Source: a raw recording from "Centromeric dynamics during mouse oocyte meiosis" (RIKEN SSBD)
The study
Confocal time-lapses of mouse oocytes in meiosis, concerned with SUMO, PIAS ligases, Sgo2 and PP2A at centromeres, and with centromeric cohesion.

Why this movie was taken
It is one of eight listed recordings of oocytes expressing tagged SUMO1, SUMO2 or SUMO3 in conjugatable (gg) form, four of them SUMO1; it was not chosen for what it shows. Left panel: fluorescence, a maximum projection of 10 planes 2.7 µm apart, so depth is lost. Green is tagged SUMO1 ("NG" in the file name may mean mNeonGreen); magenta is not named but is probably H2B-mCherry (chromosomes). Right panel: transmitted light, middle plane only. 0.085 µm per pixel, 30 µm field. 62 frames, about 10 min apart, 0 to 611.1 min; 27 are missing and black. The stage at the first frame is not recorded and no treatment is stated. Whole-field jumps are probably the microscope re-centring. Images are smoothed, gamma 0.8, with one fixed contrast per channel for this movie alone, so a weak channel can show mostly background; bleaching is uncorrected.
Question the movie was meant to answer (inferred): where is tagged SUMO1 in the oocyte, relative to the chromosomes, and does this change over time?

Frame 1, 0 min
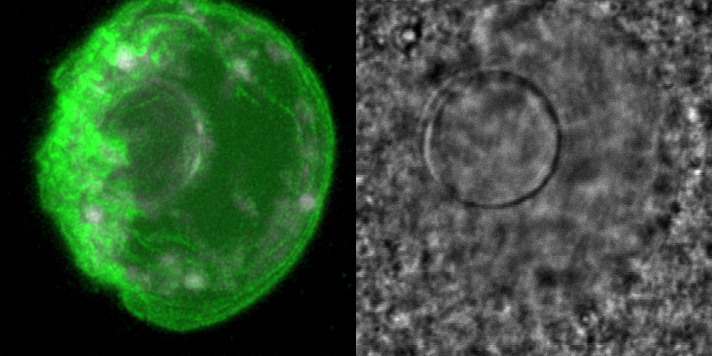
The cell is a fully grown mouse oocyte, probably still in prophase I arrest or just leaving it. Only its nucleus, the germinal vesicle, fills the field: the SUMO1-bright body is about 25 µm across, too small for a whole oocyte of about 80 µm. The sharp sphere of about 11 µm in transmitted light is its nucleolus, and granular cytoplasm surrounds the nucleus.

SUMO is attached to lysines by E1, Ubc9 and ligases such as PIAS, and removed by SENPs. When arrest ends, the envelope breaks down, chromosomes condense and a spindle forms; at anaphase I separase cuts arm cohesin while Sgo2–PP2A protects centromeric cohesin. The recording asks where SUMO1 goes along this path.

SUMO1 is now strongly nuclear, with almost no signal in the cytoplasm. It traces the rim and a bright, wrinkled sheet on one side, probably folded envelope seen face-on in the projection. SUMO1-modified RanGAP1 at nuclear pores, known from other cells, could explain this. The folding may herald breakdown, but one frame cannot show that. Probable chromatin rings the nucleolus, as in mature oocytes, and forms scattered clumps. SUMO1 overlaps several clumps, perhaps chromocentres, although the projection could superimpose separate structures.

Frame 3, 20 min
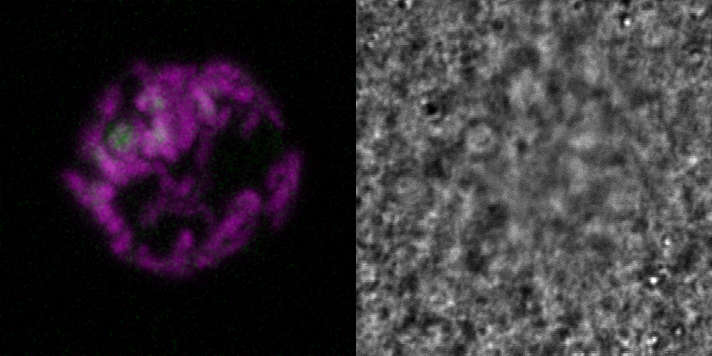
The oocyte has left prophase I arrest: its germinal vesicle broke down within these 20 minutes, so the wrinkled envelope at the start was probably already failing. The SUMO1-bright sheet is gone, and transmitted light no longer shows the large nucleolus. Cdk1 activity, known to drive this step, probably opened the pores and lamina, but did not erase the nuclear boundary: a faint SUMO1 outline still encloses the chromosomes, probably envelope remnants. A nucleus this size holds only 3–4% of the oocyte's volume, so spilling its free SUMO1 into the cytoplasm could dim it some thirtyfold; removal by SENPs may add to this, but the movie cannot separate the two.

The chromosomes have condensed into thick, brighter masses, still spread over about 20 µm in a hollow arrangement inherited from the nucleus. Weak SUMO1 persists along them, with several brighter patches on the crowded side where the nucleolus lay, possibly centromeric heterochromatin released from its rim. A round SUMO1 body of about 2.5 µm lies among them. A small ring in transmitted light matches that body, which may be a nucleolar remnant.

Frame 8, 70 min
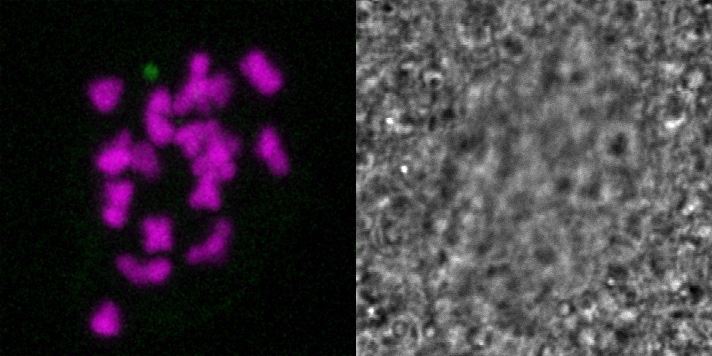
The oocyte has entered prometaphase I: condensin-driven compaction, probably, has turned its chromosomes into short, thick, mostly separate bodies. A thin loop of chromatin still visible at 50 min has been drawn into compact masses by 70 min. Many of these are probably bivalents, homologues joined by chiasmata and arm cohesin; one has a clear cross shape. They remain scattered over about 24 by 17 µm with no metaphase plate.

The old nuclear territory is not yet dispersed. A very faint SUMO1 outline still encloses the chromosomes, and at 30 min SUMO1 inside it is several times brighter than just outside. The outline loosens and widens, from about 18 by 22 µm at 30 min to roughly 23 by 28 µm at 70 min. Envelope or pore-bearing membrane left around the forming spindle would explain this, and would also help keep the cytoplasm within smooth and granule-poor.

SUMO1 leaves the chromosomes gradually: a faint general excess over them is still present at 50 min but almost gone by 70 min, and one brighter spot is seen only until 30 min. SENP removal or loss of the modified proteins could explain this. The round SUMO1 body shrinks from roughly 2.5 to 1.3 µm and ends up clear of the chromosomes, so it is a separate body, possibly a dissolving nucleolar or other nuclear remnant.

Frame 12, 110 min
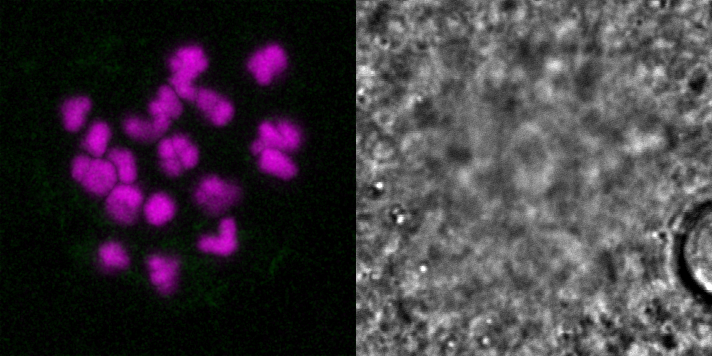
The oocyte stays in prometaphase I, still condensing and individualising its chromosomes. The crowded central mass seen at 70 min resolves by 90 min, and by 110 min roughly 18 to 20 rounder bodies can be told apart, close to the 20 bivalents of a mouse oocyte. One shows four lobes, as expected if its paired homologues are still joined. Their territory changes from about 24 by 17 µm to a rounder 20 by 21 µm, with no plate. In other mouse oocytes, a growing microtubule ball moves bivalents to its surface before they align; something similar may be rearranging them here, but depth is lost and microtubules are unseen.

The SUMO1 outline around the chromosomes is starting to gather. At 90 min it is a barely visible haze, and by 110 min it has become faint strands and patches along one side of the territory, where the outline ran before. Collapse of leftover nuclear envelope, still carrying SUMO1-modified pore proteins, is the likeliest reading.

The round SUMO1 body is dimmer at 90 min and undetectable at 110 min, so this nuclear remnant has probably dissolved, unless it drifted out of the imaged volume. Chromosomes remain SUMO1-negative at this contrast.

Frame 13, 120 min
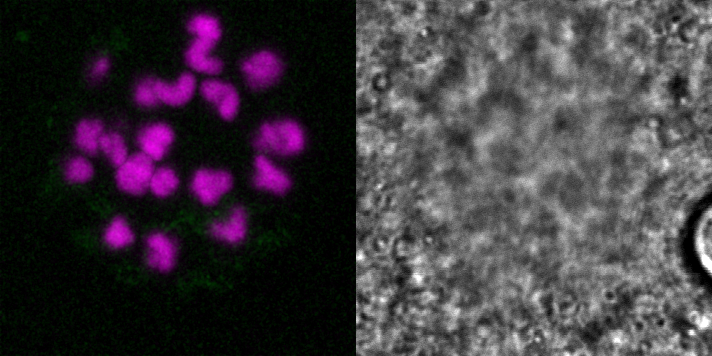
The oocyte remains in early prometaphase I, with its probable bivalents still jostling and turning rather than congressing. Their territory stays about 20 by 22 µm with a largely empty interior and no plate. After allowing for a shared drift of 1–2 µm, neighbours have changed position by a similar distance: two bodies pressed together on one side now have a gap between them, while the four-lobed body has lost its visible lobes and lies against a cluster, probably because it rotated. Early microtubule pushing and kinesin or kinetochore pulling could do this, but neither is labelled.

SUMO1 still avoids the chromosomes. Its strands are clearer and form a thickening arc around one side of the territory, with fainter pieces continuing around the rest. This broken shell, about 23 µm across, roughly follows the limit of the granule-poor cytoplasm, as expected of envelope remnants around the forming spindle. In fixed mouse oocytes lamin A/C likewise surrounds the assembling spindle (PMC11503394), and SUMO1-modified RanGAP1 can stay with pore-bearing membranes outside the nucleus (PMC4671610, in other mammalian cells). Spindle material is less likely in this place.

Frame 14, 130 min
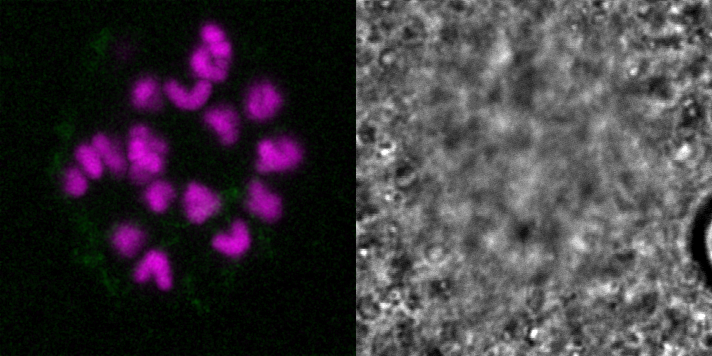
The oocyte remains in early prometaphase I: its chromosomes are moving and turning, but not yet congressing. Their territory stays about 20 by 22 µm around a largely empty interior, while individual bodies shift by anything from almost nothing to nearly 3 µm. Such unequal steps suggest local forces, probably early microtubules and motors, as well as shared drift. Two neighbours now overlap in one mass, which may be only superposition in depth, and a dim outlying body has almost vanished, probably by leaving the imaged volume.

Rotation gives clearer views of several bodies: a smooth arc, two V shapes and one with a dark centre. Bends and rings like these fit bivalents held by chiasmata and arm cohesin, so homologues are probably still joined.

SUMO1 remains undetectable on most chromosomes. Its broken shell has sharpened into strands that wrap around two sides of the territory, about 24 µm across, and enclose nearly all the chromosomes. One strand runs between chromosomes and touches one, probably because the shell's upper or lower face is projected onto them. A shell outside the chromosomes fits envelope remnants better than a SUMO1-labelled central microtubule ball.

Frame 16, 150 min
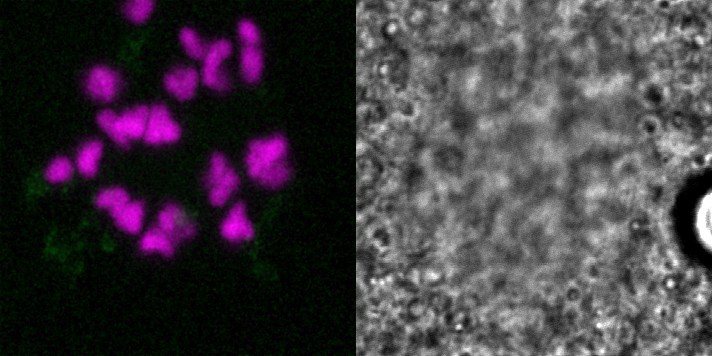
The oocyte is still in early prometaphase I, and over these 20 minutes its chromosomes change neighbours more than they congress. Even allowing for a shared drift of roughly 1–3 µm, most bodies can no longer be matched with confidence. Several now abut in a short row across the territory, which remains about 21 by at least 22 µm with large chromosome-free areas and no plate. Early microtubules and chromosome-bound motors probably drive this reshuffling.

Several bodies now look elongated or two-lobed. Rotation could explain this, as could early tension on bivalents, but kinetochores are unlabelled. A bright body at the field edge may be the faint outlier of 130 min, returned to the imaged volume.

The SUMO1 shell has come apart into separate clumps and short strands, mostly still where its outline ran, on both flanks and beyond one end of the territory. Envelope remnants pulled away and gathered by early microtubules would behave this way. A faint patch overlaps one cluster, perhaps by superposition, while most chromosomes remain SUMO1-negative.

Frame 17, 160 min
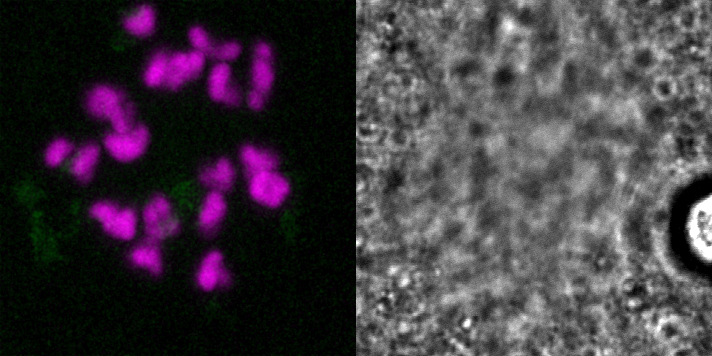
The oocyte is still in early prometaphase I, and its chromosomes keep changing partners without forming a plate. The row that crossed the territory at 150 min has broken up: a crescent-shaped body now sits there beneath a neighbour that has come into contact with it, leaving a chromosome-free space, about 7 µm at its narrowest, ringed by the remaining bodies. The territory is about 21 by 24 µm, with bodies moving unequally, so more than drift is involved. In other mouse oocytes, bivalents gather around the surface of a spherical microtubule mass as a belt before the spindle elongates (PMC12457643). This ring could be an early form of that, but the projection could also mimic it.

SUMO1 still does not mark most chromosomes. A patch of about 2.5 µm now shows in the gap beside the cluster that carried overlapping signal at 150 min, and some overlap remains. Part of that signal was therefore probably a neighbouring structure rather than chromosome-bound SUMO1. The clumps on one flank are gathering into thicker masses, so the former shell continues to condense.

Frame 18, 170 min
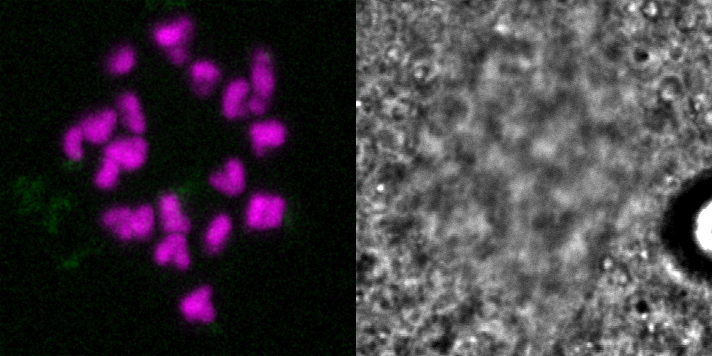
The oocyte remains in prometaphase I, but its probable bivalents are now more separate and more clearly arranged around the chromosome-free centre, which is still about 7 µm at its narrowest. About 18 or 19 bodies can be told apart, near the expected 20. On one side, two that overlapped at 160 min appear to have moved about 2 µm in opposite directions, opening a gap; below, another seems to have moved outward by some 3 µm. Opposite directions cannot be shared drift. The ring's persistence slightly favours the chromosome belt described around a growing microtubule mass, though microtubules and depth remain unseen.

A blocky four-lobed body and V- or heart-shaped ones fit homologues still joined by chiasmata and arm cohesin.

The SUMO1 patch in the gap persists, somewhat smaller, and now partly overlaps the tip of the neighbouring chromosome cluster. Since most of it lies on no chromosome, it is probably a separate structure passing in front or behind. The SUMO1 clumps flanking the territory persist as well, as remnants of the shell would.

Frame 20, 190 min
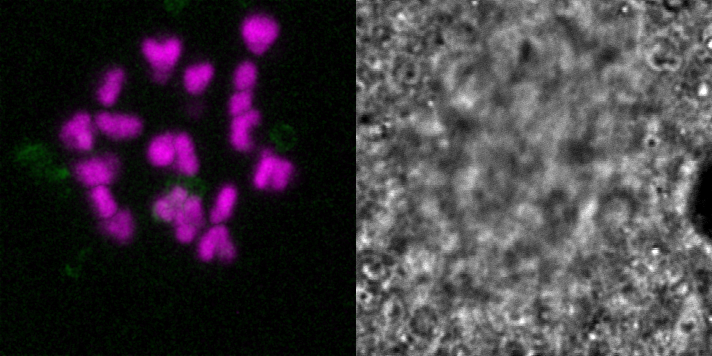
The oocyte remains in prometaphase I, still reshuffling its probable bivalents without forming a plate. The ring of 170 min has not held: two bodies side by side now occupy its formerly empty centre, which weakens my reading of it as a chromosome belt, although they could lie above or below the hollow. Chromosomes have also drawn in along one axis, their territory going from about 19 by 26 µm to 20 by 21 µm. Shared drift cannot produce that shortening, but rotation in depth could, as could microtubule and motor forces gathering outliers. Heart- and V-shaped bodies still fit joined homologues.

SUMO1 material is compacting into fewer, brighter pieces. The largest lies beside the lower central cluster and partly overlaps it; because it spills past the chromatin edge, it is probably an adjacent structure, not centromeric. Just outside the chromosomes one piece is now a thin ring of about 2 µm. A hollow outline is what a membrane that has closed on itself would give, so envelope remnants rounding up are more plausible than spindle-organising material. Most chromosomes stay SUMO1-negative.

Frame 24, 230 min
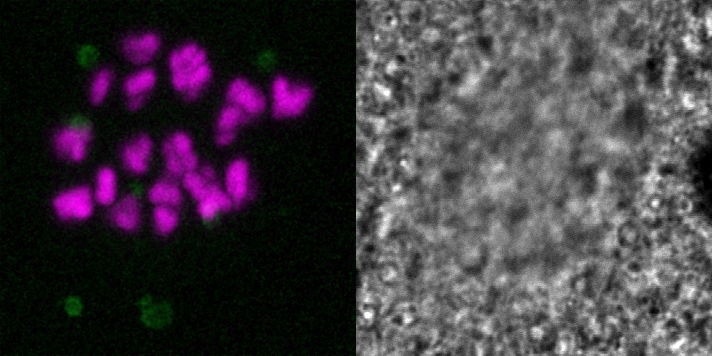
The oocyte is still in prometaphase I, about 3.5 h after envelope breakdown, and its bivalents have regrouped without forming a plate. Their territory, about 20 by 21 µm at 190 min, had already shortened to about 18 µm along one axis by 200 min, and now measures about 22 by 17.5 µm. The chromosomes lie in two loose groups with a sparse band between them. This is not anaphase: V-shaped and lobed bodies still fit joined homologues, and no sets have drawn apart in parallel. A spindle starting to elongate could reshape the territory, but rotation in depth could too.

The SUMO1 remnants have finished rounding up. At 200 min several were already hollow or tubular, one with a bright rim about 2.5 µm across; by 230 min some seven compact bodies of about 1–2.5 µm replace the clumps. Several lie among or around the chromosomes; two lie some 6–8 µm away, apparently in granular cytoplasm. Wisps turning into hollow bodies suggest membrane, probably bearing pore proteins, that has closed into vesicles. Acentriolar microtubule-organising centres are a weaker alternative. Small overlaps with chromosomes remain, but no repeated centromeric pattern appears.

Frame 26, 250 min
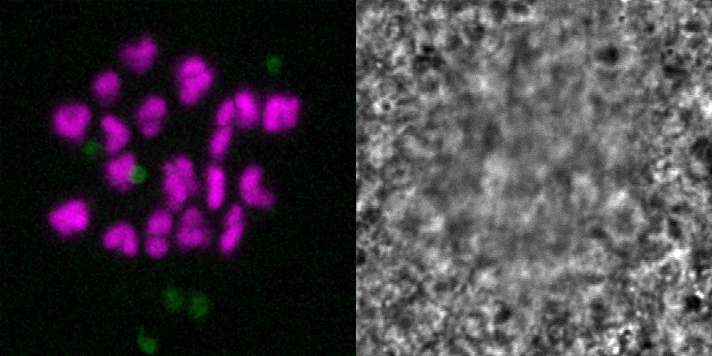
The oocyte remains in prometaphase I, about 4 h after envelope breakdown, with its bivalents spreading apart rather than congressing. The two loose groups of 230 min were transient: about 18 bodies now lie more evenly over roughly 21 by 19 µm, with no plate. Several on one side are rod-like or two-lobed and roughly parallel, which could reflect early tension along a forming spindle axis, or chance rotation.

The SUMO1 bodies move independently of chromosomes. The two that overlapped chromatin at 230 min were clear of it by 240 min, supporting superposition. Another brightened beside a chromosome at 240 min and now partly overlaps its side, again spilling beyond it. Outside the chromosomes, two bodies have become three, spread over about 5 µm. One of the two was elongated and clearly hollow at 240 min, and two round bodies now lie near its place, so it probably divided or resolved into two vesicles. That suits membrane better than microtubule-organising centres, which would be expected to gather at forming poles. No centromeric SUMO1 pattern appears.

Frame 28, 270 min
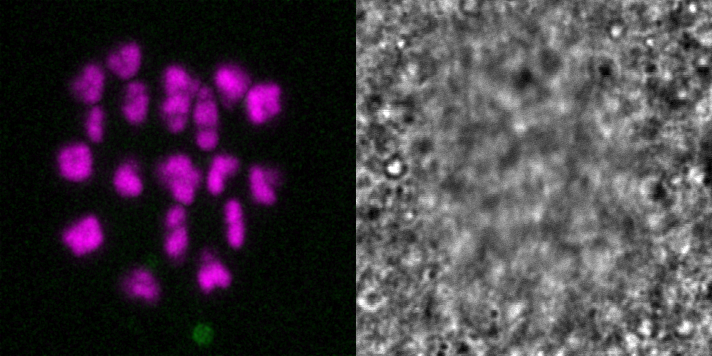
The oocyte remains in prometaphase I, but its bivalents are probably now being stretched and oriented along a common axis. Their territory has changed from about 21 by 19 µm to 19 by 22 µm, and at least five rod-like or multi-lobed bodies lie roughly parallel to its new long axis, on both sides of the territory rather than just one. This favours tension along an elongating spindle over the chance rotation I allowed at 250 min, although kinetochores and microtubules are unseen and tilting in depth could contribute. About 18 bodies remain spread along the axis, without a plate or separating sets.

Most SUMO1 bodies have gone within these 20 minutes. Six were clear at 250 min; one bright body, about 1.8 µm wide, now lies beyond one end of the territory, 5 µm from the nearest chromosome, and a small dim one lies beside a chromosome at the same end. The body that touched a chromosome is no longer seen there while the chromosomes persist, again arguing against a centromeric pool. The surviving bright body holds about half the signal of the three that lay in that region, so simple merging of all three is unlikely; the rest probably dispersed or left the imaged volume.

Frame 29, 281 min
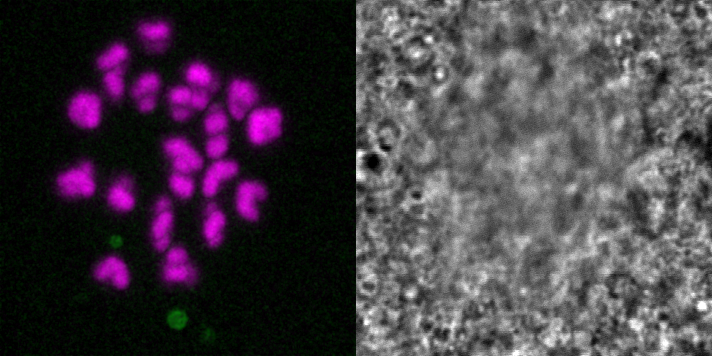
The oocyte is still in prometaphase I, and its chromosomes have swirled together by roughly 15–18° rather than congressing. Matching by order and shape, bodies on one flank moved along the long axis while those opposite moved the other way, and the two ends shifted sideways in the same turning sense. Most rods, however, tilted only slightly and still lie along the axis. That fits bivalents held under tension by a forming spindle while its contents rearrange, although rotation of the whole assembly, or of the cell, could contribute. One inner body moved against its neighbours, so the turn was not fully rigid. The territory is about 19 by 23 µm, without a plate.

The outlying SUMO1 body shifted about 2.5 µm in the same sense as the nearby chromosomes, so the movement reaches at least 5 µm beyond them. That suits a turn of the spindle region or of the cell as a whole. The smaller body beside a chromosome, faint at 270 min, is now clear and separate from it. The chromosomes themselves remain SUMO1-negative.

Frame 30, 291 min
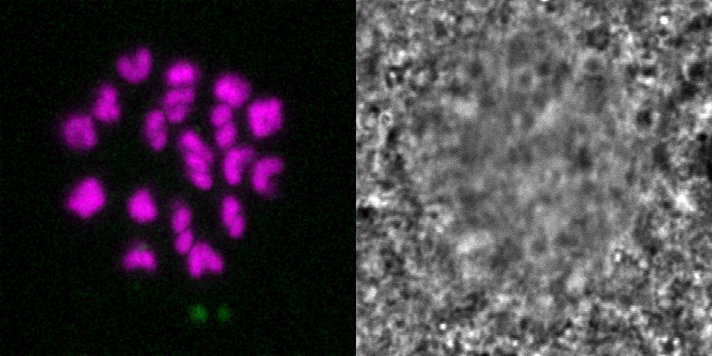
The oocyte is still in prometaphase I, and its chromosome assembly has turned back: after rotating one way between 270 and 281 min, it has now rotated about 10° the other way while shortening. Bodies on opposite flanks moved in opposite directions, as did those at the two ends, each reversing its earlier step, so this is a real turn and not drift. A back-and-forth movement suggests rocking of the spindle or of the whole oocyte rather than steady circulation of the spindle's contents. The territory shrank along its long axis from about 23 to 19.5 µm, mostly because the outlying bivalent at one end moved in by about 3 µm. That could be the start of congression, but tilting in depth would also shorten it, and there is no plate.

Several rods remain roughly parallel, their two lobes aligned along them. This fits joined homologues under tension, probably from spindle microtubules.

The outlying SUMO1 body also moved back, by about 1.9 µm, keeping its distance from the chromosomes but dimming, while its fainter neighbour came closer. The smaller body is no longer separate; a dim smudge now overlaps the adjacent chromosome where it should have been carried, so superposition remains likelier than new centromeric SUMO1.

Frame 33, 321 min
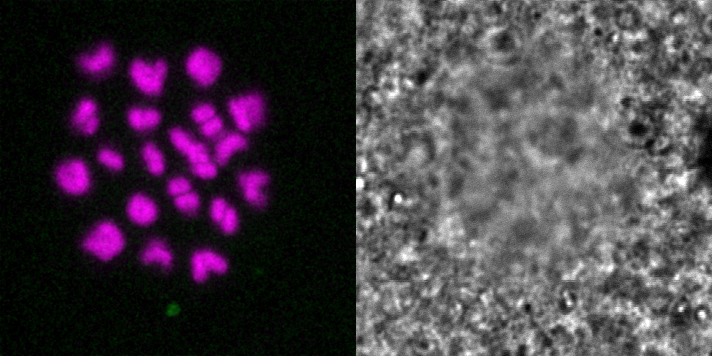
The oocyte remains in prometaphase I, about 5 h after envelope breakdown, and its bivalents are spreading apart and reorienting rather than congressing. End-to-end chains at 301 min have broken up by 321 min, leaving about 20 bodies spaced more evenly over roughly 18 by 20 µm. The assembly turned only about 5° further to 301 min, in the backward sense; after that, bodies at the end farthest from the SUMO1 bodies appear to have moved sideways by up to about 3 µm while those at the near end shifted less, so local rearrangement outweighs any common turn.

The rods have lost much of their parallel order, including the long central body, now oblique. This weakens my case for stable tension along one axis. Kinetochore attachments in mouse oocytes are known to be repeatedly corrected, which could explain this, as could rotation in depth.

The brighter outlying SUMO1 body moved about 2 µm against the nearby chromosomes and has shrunk to about 1 µm. A faint second body lies about 8 µm from it; this is probably its former neighbour, because the pair had already separated to a similar distance by 301 min. Two bodies drifting apart and fading do not behave like a spindle pole being assembled. The chromosome-overlapping smudge has gone, again favouring superposition.

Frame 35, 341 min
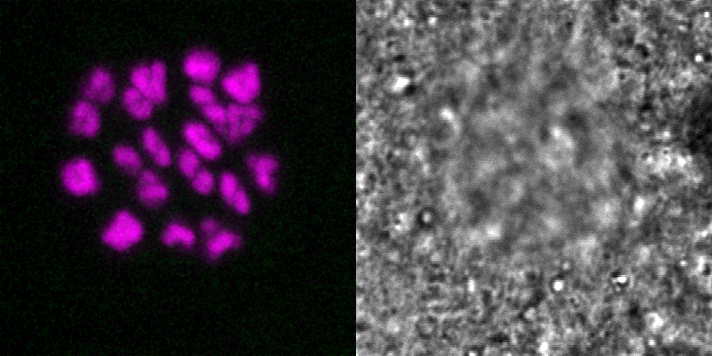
The oocyte is still in prometaphase I, about 5.5 h after envelope breakdown, and its chromosomes have drawn together along one axis while continuing to turn. Their territory shortens from about 20 to 18 µm, its width unchanged: bivalents at the end nearest the former SUMO1 bodies moved inward by 1–2 µm, as did an outlier opposite. One flank also moved up to 2 µm while the other stayed almost still, so internal rearrangement exceeds drift. Congression forces could do this; dimming of several bodies suggests tilting in depth contributes.

At least five inner rods or two-lobed bodies now lie roughly parallel, oblique to the earlier axis. Most already did at 321 min, so I overstated the loss of order: tension may have reoriented rather than failed. A plate seen face-on is unlikely, because its stretched bivalents should point along the line of sight.

The last SUMO1 bodies have vanished, through dispersal or leaving the imaged volume, and the chromosomes remain SUMO1-negative. In mouse oocytes, microtubule-organising centres merge and persist at the two poles as the spindle forms (PMC4501430); loss of the SUMO1 bodies before any plate exists is further evidence that they were not these centres.

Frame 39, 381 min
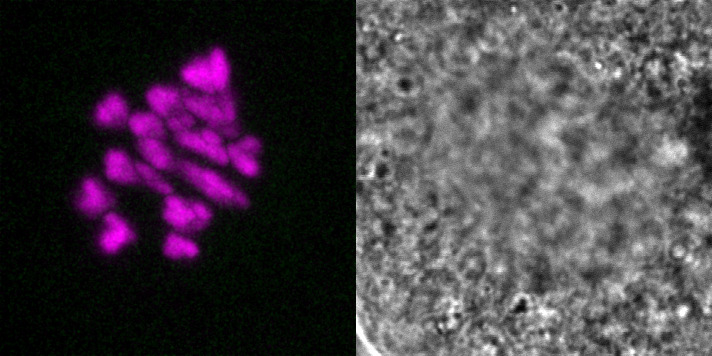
The oocyte is probably reaching late prometaphase I, about 6 h after envelope breakdown, as spindle forces stretch its bivalents along a shared axis and begin to narrow their distribution. They are still spaced much as before at 351 min, so most of the change falls within the next 30 minutes. By 381 min several long, tapered bodies lie side by side. One measures about 7 µm, against 4–5 µm for the longest central rod before, although two overlapping bivalents could mimic this. The chromosomes now occupy about 20 µm across the rods but only 15–16 µm along them, as expected when bivalents gather toward an equator.

This strengthens the case that tension had reoriented rather than failed: paired kinetochores are probably pulled toward opposite poles while chiasmata and arm cohesin resist. Compact, heart-shaped bodies on one flank still lie away from the midzone, so there is no tight plate, and no two sets have separated as in anaphase. SUMO1 remains undetectable on chromosomes, even under this probable tension.

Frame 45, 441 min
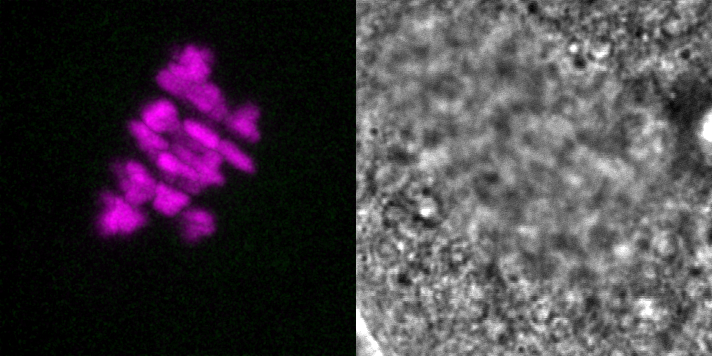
The oocyte has probably reached an early, imperfect metaphase I, about 7 h after envelope breakdown: its bivalents have congressed into a band across their shared axis. Along the rods, the chromosomes spanned about 15 µm until 391 min but only about 11 µm by 421 min, and they hold that at 441 min, while the band stays about 19 µm long. The bivalents that lay away from the midzone on one flank have mostly joined it, probably through kinetochore and chromosome-arm forces. Most inner rods remain parallel, as expected for homologues pulled toward opposite poles but still joined.

Granule-poor cytoplasm now extends past the band in the rods' direction, fitting an organelle-excluding spindle, though microtubules are unlabelled. The band is still ragged, and no two sets have separated, so anaphase has not begun. Two rods lying end to end span about 7 µm, so the long body at 381 min may likewise have been two bivalents. SUMO1 remains undetectable on the chromosomes, even in this plate-like arrangement.

